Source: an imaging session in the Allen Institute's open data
# Strong patterns quiet most inhibitory neurons in the upper visual cortex of a running mouse

A stronger stimulus is usually expected to recruit more inhibition. In this patch of primary visual cortex, most inhibitory neurons did the opposite. Three quarters of them were more active when the mouse ran in front of an empty grey screen than after a second of high-contrast grating. Only about one in eight showed a sustained rise with contrast.

The obvious explanation is that the few inhibit the many. That fits slowly drifting gratings. It fits fast ones poorly, because the majority then fell faster and further although the minority responded less. The whole arrangement also depended on the animal's state. During two long rests, perhaps with the mouse drowsy or its eyes closed, the inhibitory network all but stopped responding to the gratings, although a particular set of its cells became more active.

## The circuit and the experiment

Other work divides cortical inhibitory neurons into a few families. Parvalbumin (PV) cells inhibit the cell bodies of excitatory neurons and tend to follow local excitation. Somatostatin (SST) cells inhibit dendrites and most other inhibitory cells, and respond well to large patterns. VIP cells inhibit SST cells and are active during running. Layer 1, just beneath the surface, has its own inhibitory cells among the long-range inputs.

Here all these families carried the calcium indicator jGCaMP8s, and nothing in the recording tells them apart. Any family name given to a group below is an inference from its behaviour. Excitatory cells were not visible, and very quiet inhibitory cells may have been missed.

The mouse was a female of five and a half months, head-fixed on a disc, with no task or reward. Eight planes, each 400 µm square and from 35 to 300 µm deep, were imaged about 9.5 times a second for an hour. They held 499 cells, after discounting those that appeared to be seen twice. Activity is given as percentage change from baseline fluorescence (ΔF/F), and differences in it as "points".

The mouse saw 1,091 drifting gratings in eight directions, each lasting 2 s and followed by 1 s of grey. Their size was not recorded and is assumed to have been large. Two blocks varied contrast from 5% to 80% at a drift rate of 1 Hz. Two varied the drift rate from 1 to 15 Hz at 80% contrast. There were 29 blank trials, and six minutes of grey halfway through. The logged stimulus times ran 20 s early and were corrected against the cells' responses. The logged conditions were only numbered, so their order was inferred. The responses bore it out, though they could not confirm the two fastest rates. The mouse ran on 73% of trials, typically at about 8 cm/s. Activity levels below are for running trials unless stated otherwise.

## Contrast suppresses three quarters of the cells

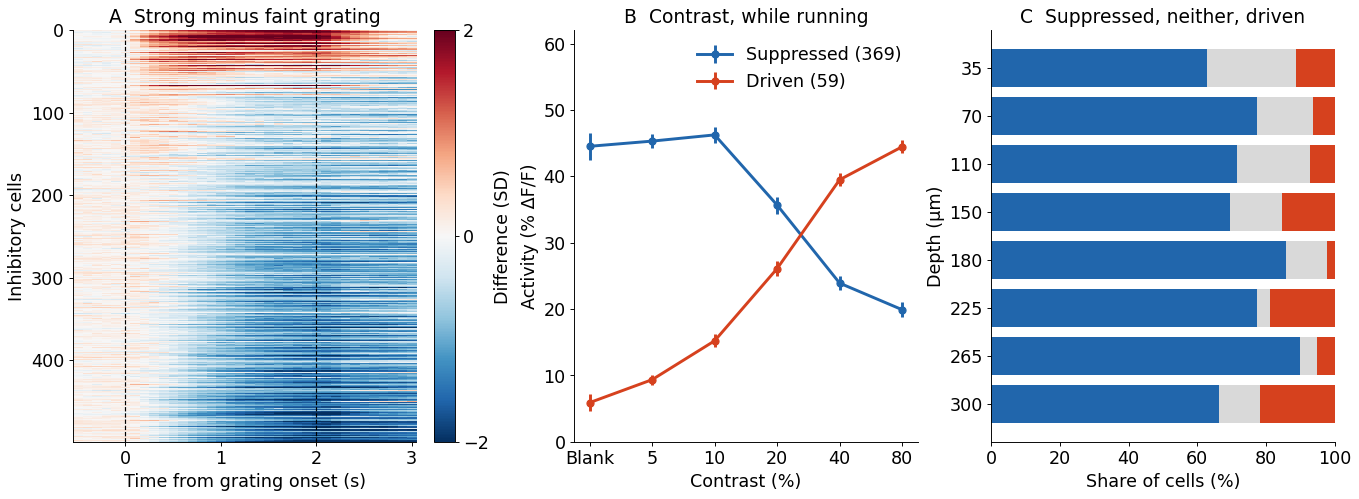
Panel A shows each cell's response to 80% contrast minus its response to 5%, with cells ordered by one block and displayed from the other. Across all trials, 369 cells (74%) were significantly less active in the last second of the strong grating, and 59 (12%) were more active. I call these the suppressed and the driven cells. The other 71 showed no reliable difference in that second.

The suppressed cells sat at 45% ΔF/F during blanks and stayed there at 5% and 10% contrast (panel B). They then fell to 36, 24 and 20 at contrasts of 20%, 40% and 80%. Their high level in faint gratings was therefore mostly ongoing activity, which stronger gratings removed. They made up 63% to 90% of the cells at every depth, including layer 1 (panel C). Averaged over all 499 cells, activity was 15 points lower at the highest contrast than at the lowest.

The suppression was robust. Of 256 cells significantly suppressed in the first contrast block, 255 changed in the same direction in the second, and shifted stimulus sequences typically yielded no such cells. Contrast did not alter running speed, and 358 cells were suppressed on running trials alone. The surrounding mesh of inhibitory axons and dendrites, the neuropil, dimmed too, but it does not explain the result. With no correction for its light, 372 cells were suppressed, and with all of it subtracted, 302.

Suppression by contrast is known in VIP cells (Millman and colleagues, eLife, 2020). The surprise is its reach, since VIP cells are a minority of inhibitory neurons. Using gratings up to 60 degrees wide and lasting half a second, Bugeon and colleagues (Nature, 2022) found that most inhibitory families were mainly excited, and responsive PV cells almost always so. The suppressed group here is so large that it probably includes PV and layer 1 cells. One plausible mechanism is that a large, sustained pattern lowers the activity of the local network as a whole, so that these cells lose excitation as well as gaining inhibition. Stimulus duration matters too. Suppression by slow gratings took most of a second to develop, and in the first half second a quarter of all cells were excited, so a brief stimulus would give a different picture.

## A small group rises with contrast

The driven cells were nearly silent on grey. They climbed from 6% ΔF/F in blanks to 9, 15, 26, 40 and 44 across the five contrasts. Their steepest rise came between 10% and 40%, the range over which the majority fell. Their share varied unevenly with depth, reaching about a fifth of cells at 225 and 300 µm but only 5% in the plane between.

They preferred slow motion, with 35 of the 59 responding best at 1 Hz. They also distinguished directions more often than the majority did. With strong, slow gratings, 88% of driven cells responded differently to different directions, against 60% of suppressed cells.

This profile resembles that of SST cells, which Millman and colleagues found to favour high contrast. Such cells are thought to pool excitation from a wide area of cortex, so a large pattern suits them. If that is what they are, rising contrast shifts inhibition towards the dendrites of excitatory cells and away from the other inhibitory routes. Fewer active inhibitory cells need not mean less inhibition where it counts.

## Fast gratings drive the minority less but suppress the majority faster

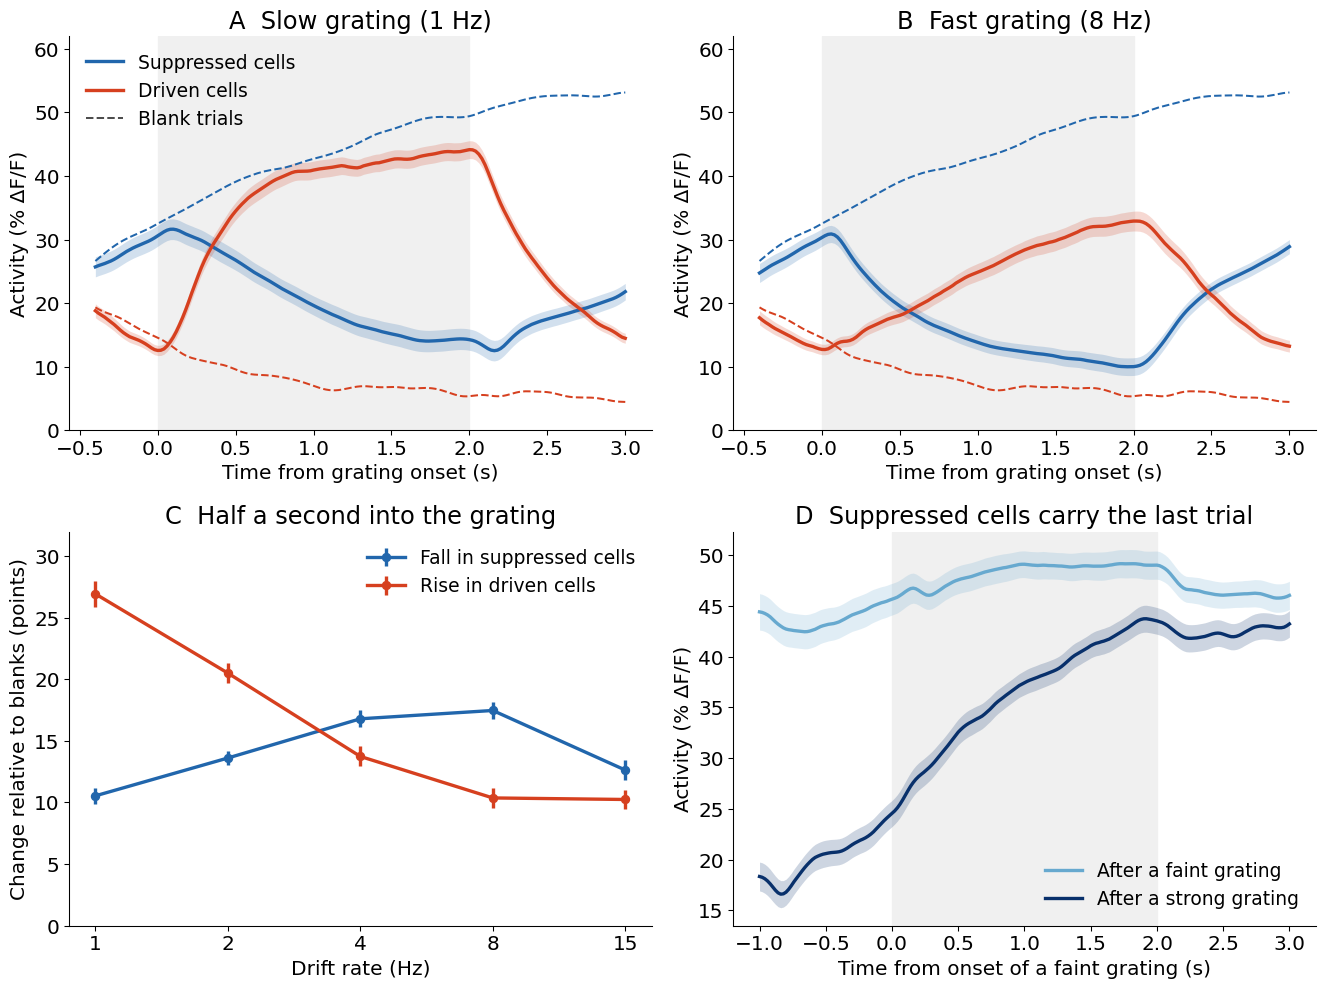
At 1 Hz the sequence was the one expected if driven cells inhibit the rest (panel A, with the grating shaded). Driven cells completed half their rise in 0.34 s. Suppressed cells completed half their fall in 0.82 s.

At 8 Hz the driven cells lost their lead (panel B). Suppressed cells were halfway down by 0.48 s, while driven cells crept upwards and reached halfway only at about 0.8 s. Both groups were still recovering from the previous grating, however, as the blank trials show (dashed lines). Measured against blanks, the two began to change together, and their half-times of 0.52 and 0.70 s were not reliably different.

The sizes of the two responses clearly disagreed (panel C). Half a second into a 1 Hz grating, driven cells had risen 27 points relative to blanks and the majority had fallen 11. At 8 Hz the rise was only 10 points, which should have released the majority, yet their fall grew to 17. This appeared in both blocks and with or without neuropil correction. It persisted into the grating's last second, when driven cells stood at 42% ΔF/F for 1 Hz and 30% for 8 Hz, and the majority at 16% and 12%. Late suppression was deepest at 2 Hz (9%) and still substantial at 15 Hz (20%). Even for identical gratings, a trial with more driven activity brought little extra suppression. The correlation was −0.15 for strong, slow gratings and +0.05 at 2 to 8 Hz.

With gratings of 4 to 8 Hz, suppressed cells in the two deepest planes were typically halfway down in under 0.4 s, against 0.5 to 0.6 s for the cells above. They did not start earlier, but levelled off sooner after a smaller fall. At 1 Hz all depths took 0.8 to 0.9 s. Slow gratings also briefly excited 60 cells outside the driven group, with a peak near 0.4 s. These transient cells were twice as common at 35 to 70 µm, roughly layer 1, as deeper down (20% against 9%).

The average activity of the driven cells thus cannot by itself set the suppression. My guess is that fast gratings withdraw an excitatory input. There is a candidate. Saleem and colleagues (Neuron, 2017) described a rhythm in the thalamic input to mouse visual cortex that is strong on a grey screen, grows with running and is suppressed by contrast, much like the majority here.

Other readings remain open. About a third of the driven cells did respond within 0.4 s to fast gratings, and they, or inhibitory cells below the imaged depth, might be enough. Slow gratings may also supply extra excitation that masks early inhibition. The brief dip in the suppressed cells just after a slow grating ended (panel A) hints at this.

## Suppression outlasts the grating by seconds

The suppressed cells carried one trial into the next (panel D). Two to three seconds after a strong, slow grating had ended, with the next grating already on screen, they were still 9 points lower than after a faint one (standard error 1). That is a third of the effect of the current grating's contrast. One trial later, five to six seconds after the end, the deficit was 3 points. These figures allow for running speed. The driven cells carried over only 1 to 2 points.

The start of recovery depended on what had caused the suppression. In the second after a grating of 4 to 8 Hz, the majority regained 19 points. After a 1 Hz grating they regained only 7, and 93% of them recovered more after the fast gratings. The same cells can evidently brighten quickly, so the sluggishness of the indicator does not explain that delay. The head start was gone two seconds after the grating ended, however. In the six cases where a blank followed a fast grating, the cells still took about three seconds to recover.

The lingering suppression could reflect slow inhibition through GABA-B receptors, or adaptation of the excitatory cells that feed the majority, and the slow build-up of calcium signals may add to it. The recording cannot choose between these. In any case, the pause between two gratings was not a neutral baseline for most of these cells.

## On a grey screen the groups are not opposed

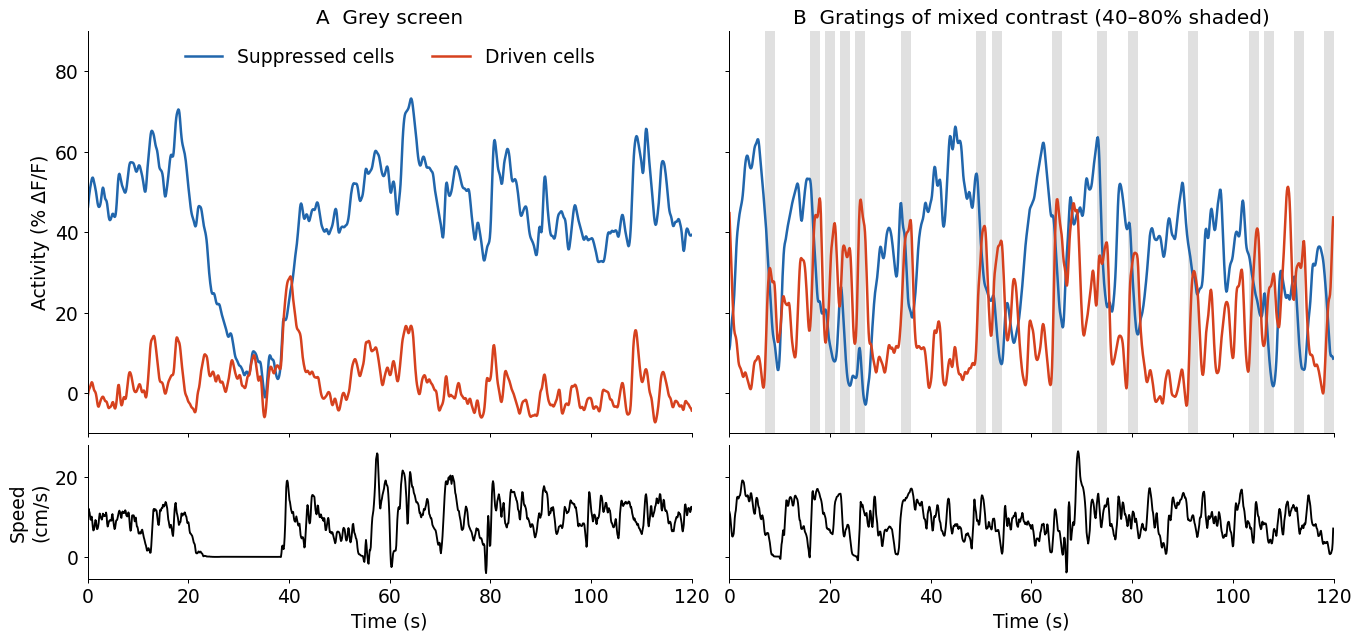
If the two groups formed a simple seesaw, a spontaneous rise in one should push the other down. It did not. While the mouse ran through the contrast blocks, the group averages were negatively correlated, at −0.43 (panel B shows a sample). While it ran in front of the grey screen, they were positively correlated, at +0.36 (panel A). Small bursts in the driven cells rode on peaks in the majority.

Shared neuropil light may inflate that figure, which fell to near zero with all of it subtracted. The coupling was firmer during steady running, at least three seconds from any stop. There it was +0.72, or +0.51 with all neuropil subtracted, against a chance range of about ±0.3.

Running acted on the groups differently. Compared with the 50 s or so of stillness on grey, it raised the majority from 24% to 47% ΔF/F, with 87% of those cells increasing. The driven cells stayed at 2 to 3% either way, apart from brief bursts such as those at the start of a run. For them, running mainly enlarged the response to a pattern.

A likely account is that both groups share inputs, from arousal systems or local excitatory cells, and that these dominate when nothing is on the screen. Opposition appears once a pattern drives the minority hard enough, or removes the majority's input.

## In long rests the network stops following the screen

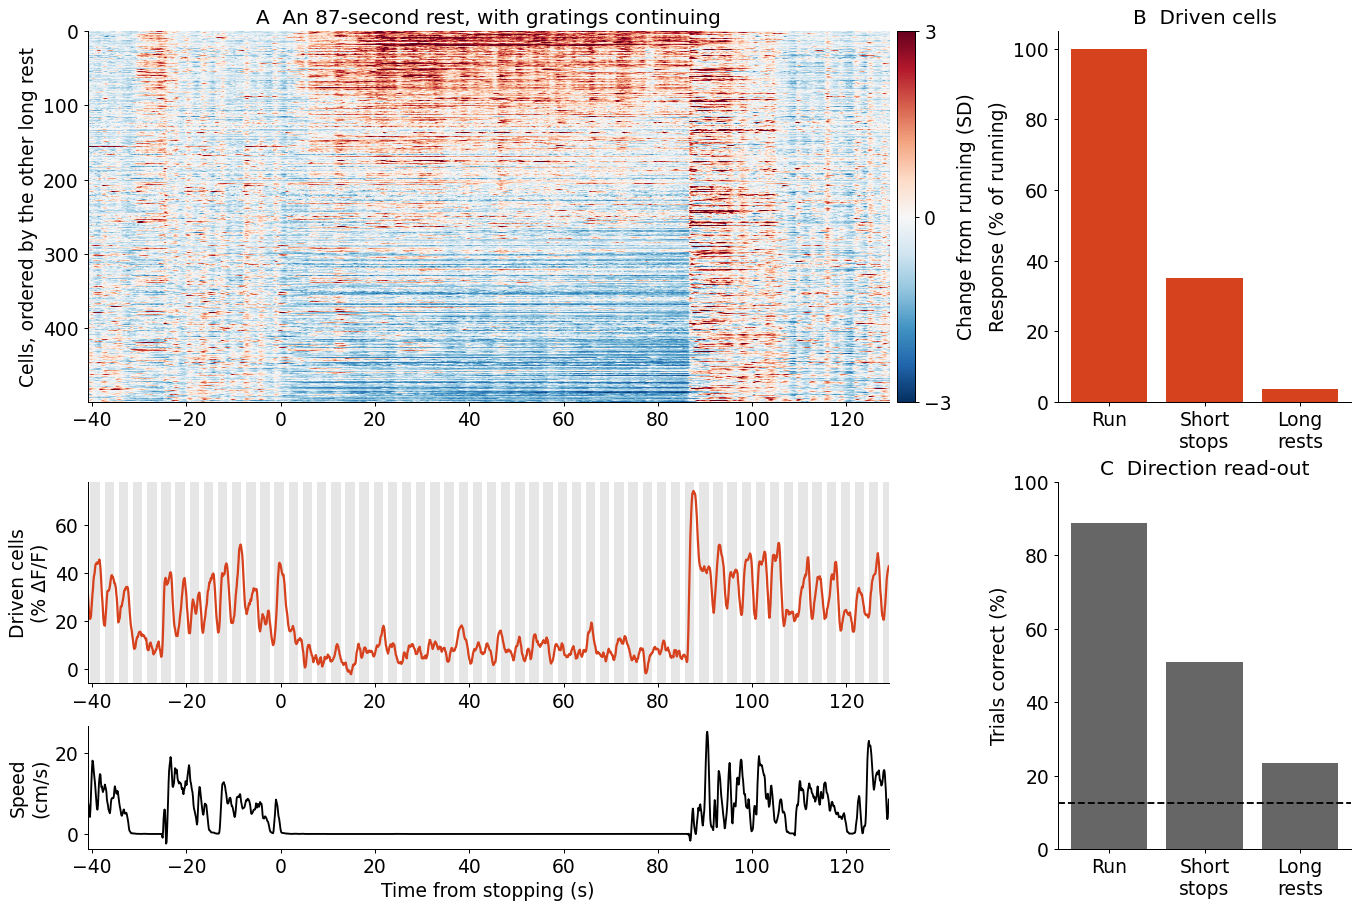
The mouse twice stood still for more than a minute, for 150 s and for 87 s. Panel A shows the second rest, with gratings shaded behind the driven cells' trace. In shorter stops, the driven cells kept 35% of their running response to strong gratings. In the long rests they kept 4% (panel B).

The loss extended to the whole population. Over the 47 strong gratings in those rests, no single cell responded significantly. Equal numbers of trials typically revealed about 390 responding cells during running and about 130 during shorter stops. A read-out of drift direction, learned from running trials, was correct on 89% of held-out running trials, 51% in shorter stops and 23% in long rests (panel C). Chance is 12.5%, so a trace of information may have remained.

The network had not simply gone quiet. In both rests, 163 cells fell and 65 rose by more than half a standard deviation relative to nearby running. The rising cells were found at every depth. They reached 55 to 62% ΔF/F, above their level of about 41% on grey, so release from the gratings seems insufficient to explain them. Their number is uncertain, falling to 27 without neuropil correction. The pattern across cells was nearly the same in the two rests, eight minutes apart, with a correlation of 0.86.

A shift of focus with posture is an unlikely cause. It should tend to brighten a cell in one plane and dim it in the next, but 24 of 25 cells apparently seen in two separately scanned planes changed the same way in both. Nor had the preparation faded, since responses returned within seconds of moving. The highest population activity of the entire hour came about a second after the first rest ended.

Time spent still did not fully predict this state. Responses faded over about half a minute in the first rest and within a few seconds in the second. One 41 s stop preserved half the response, while stops of 25 s and 36 s abolished it.

Drowsiness is a natural guess. Head-fixed mice can sleep with their eyes open (Turner and colleagues, eLife, 2020), and Bugeon and colleagues found inhibitory subtypes that are most active at low arousal. However, the neuropil showed no extra slow fluctuation of the kind sleep might bring, and no eye recording was available. Closed eyelids could account for the lost responses. What the session does show is that stillness alone does not tell whether these cells will respond to the screen.

## Faint motion in one direction lifts part of the majority

Some suppressed cells had a narrow window of excitation. At 10% to 20% contrast, one of the eight directions raised them about 12 points above their average across directions, while the opposite direction did little. This held when the cells were chosen in one block and measured in the other (42 cells one way round, 98 the other), and after allowing for running speed. The advantage was gone or small at 40% contrast and above.

Millman and colleagues found that VIP cells prefer faint front-to-back motion, and proposed that they amplify weak signals by inhibiting SST cells. The cells here may be the same kind. This is the least secure finding, however. It rests on 23 trials in the favoured direction, and I could not confirm which direction on the screen that was. The majority's mean bias exceeded chance, but the number of cells sharing the preference did not, because these cells fluctuate so strongly together.

## What this suggests about the circuit

In this one mouse, inhibitory activity in the upper cortex took three forms. During running with little to see, a broad majority of inhibitory cells was continuously active. Strong patterns replaced much of that activity with the activity of a small, more selective group. In two long rests a different mixture of cells took over and the screen hardly mattered, whether because of the brain's state or the eyelids.

Mutual inhibition between SST and VIP cells, known from other work, could account for part of the change with contrast. The number of cells involved, and their faster suppression by gratings that drove the minority less, suggest that their excitation changes too. Silencing SST cells would test this. If the reading offered here is right, that should weaken the suppression by slow gratings and leave much of the early suppression by fast ones.

